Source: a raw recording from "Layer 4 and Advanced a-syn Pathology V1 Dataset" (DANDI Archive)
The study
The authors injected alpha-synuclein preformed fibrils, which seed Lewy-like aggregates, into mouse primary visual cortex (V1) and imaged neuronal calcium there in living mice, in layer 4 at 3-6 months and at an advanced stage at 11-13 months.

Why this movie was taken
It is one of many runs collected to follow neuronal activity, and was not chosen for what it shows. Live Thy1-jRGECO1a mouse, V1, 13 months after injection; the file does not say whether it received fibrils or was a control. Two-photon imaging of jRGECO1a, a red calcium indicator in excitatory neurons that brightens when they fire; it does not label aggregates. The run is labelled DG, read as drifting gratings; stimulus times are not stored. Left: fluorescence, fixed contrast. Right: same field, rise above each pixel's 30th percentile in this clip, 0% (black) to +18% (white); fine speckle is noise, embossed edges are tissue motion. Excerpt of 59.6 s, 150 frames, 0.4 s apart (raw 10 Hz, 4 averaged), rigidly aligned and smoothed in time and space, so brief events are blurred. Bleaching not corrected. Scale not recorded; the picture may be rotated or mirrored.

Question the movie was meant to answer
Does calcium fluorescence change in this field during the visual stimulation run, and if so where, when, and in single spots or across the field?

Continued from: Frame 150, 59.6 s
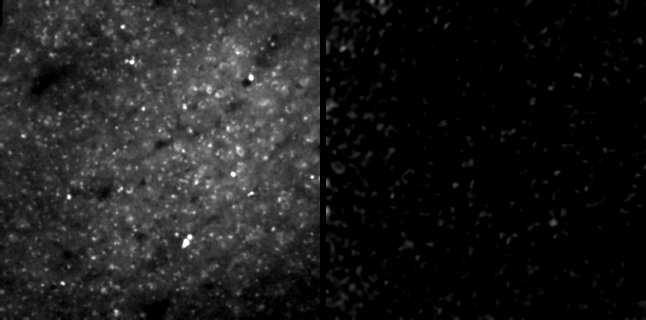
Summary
Excitatory V1 neurons fire, calcium enters their somata, dendrites and axons, and jRGECO1a brightens until pumps clear it. Here the neuropil changed more than the cell bodies. Sheets of neuropil rose and collapsed within about a second along the vessel-like gap's side and in the corner below it, by up to about 12%, while the rest of the field usually rose by 1-2% or less. Many keep a period of 4.0 s: 3.6, 7.6, 15.2, 19.6, 23.2, 26.8, 31.2, 35.2, 39.6, 43.2, 47.6 and weakly 59.2 s. Others, at 2.0, 10.4, 13.6, 21.2 and 50.0 s, fall between, and the beats near 11.6 and 55.2 s are missing. A round, soma-sized spot joined the corner at 15.2 and 23.2 s, rising 37-38% against 16-18% just around it and fading within about a second, the best candidate for a firing neuron. The tissue slid in depth most strongly at 6.8-8.0 s and again near 53.2 s, so the brightening then, including the lower-central lift, is poor evidence for activity. The whole field also declined by about 5%, probably through bleaching plus lower activity late in the clip.

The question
Yes: fluorescence changes, mainly as regional neuropil sheets on the gap side and in the corner below it, with one probable neuron, rather than in many scattered cells. The 4.0 s period, the strongest in 53 of 64 patches of the field, suggests visual drive. The same period leads in three other grating-labelled runs from this mouse and another (37, 64 and 64 of 64 patches), but not in two spontaneous runs (0 and 4 of 64), one of them from this mouse. In other V1 work, neuropil answers gratings more reliably than neighbouring cells [PMC5519560]. Sideways motion explains the sheets poorly: at 14.0 s one fades while the tissue stays displaced, and at 47.6 s one rises and falls with displacement fixed. Stray screen light, spread evenly, fits poorly too, because the vessel-like gap and the far dark edge rise much less. Stimulus-timed body movement is not excluded, and without stored times no response can be assigned to a grating. Fibril effects cannot be judged.

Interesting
1. The neuropil beats every 4 s on one side of the field. Axons and dendrites of a patch of cortex driven by a repeating stimulus could do this, for instance if the stimulus matches the part of visual space mapped there. My confidence in stimulus timing is fairly high, but only moderate in why it is local. Stimulus triggers, retinotopic mapping, and pupil and running records would test it.

2. The corner neuron appears with its neuropil at 15.2 and 23.2 s, 8 s apart and both on the beat, but not distinctly at 39.2-39.6 or 43.2 s. It may prefer some grating directions, or its input may sometimes stay below firing threshold. Confidence that it is a firing cell is moderate, and low for tuning, from two events. Unaveraged 10 Hz traces with neuropil subtraction, sorted by grating direction, would test it.

3. Many compact bright objects do not gain more light than the neuropil around them during sheets, so they appear as dark discs in the fractional signal. This fits the poorly responsive lysosomal jRGECO1a seen in other V1 neurons [PMC4846379], or lipofuscin in aged cells, either of which would mask weak somatic transients. I am fairly confident that most are not firing cells, but unsure of their identity. Spectral imaging and LAMP1 staining, compared with indicator-negative littermates, would identify them.

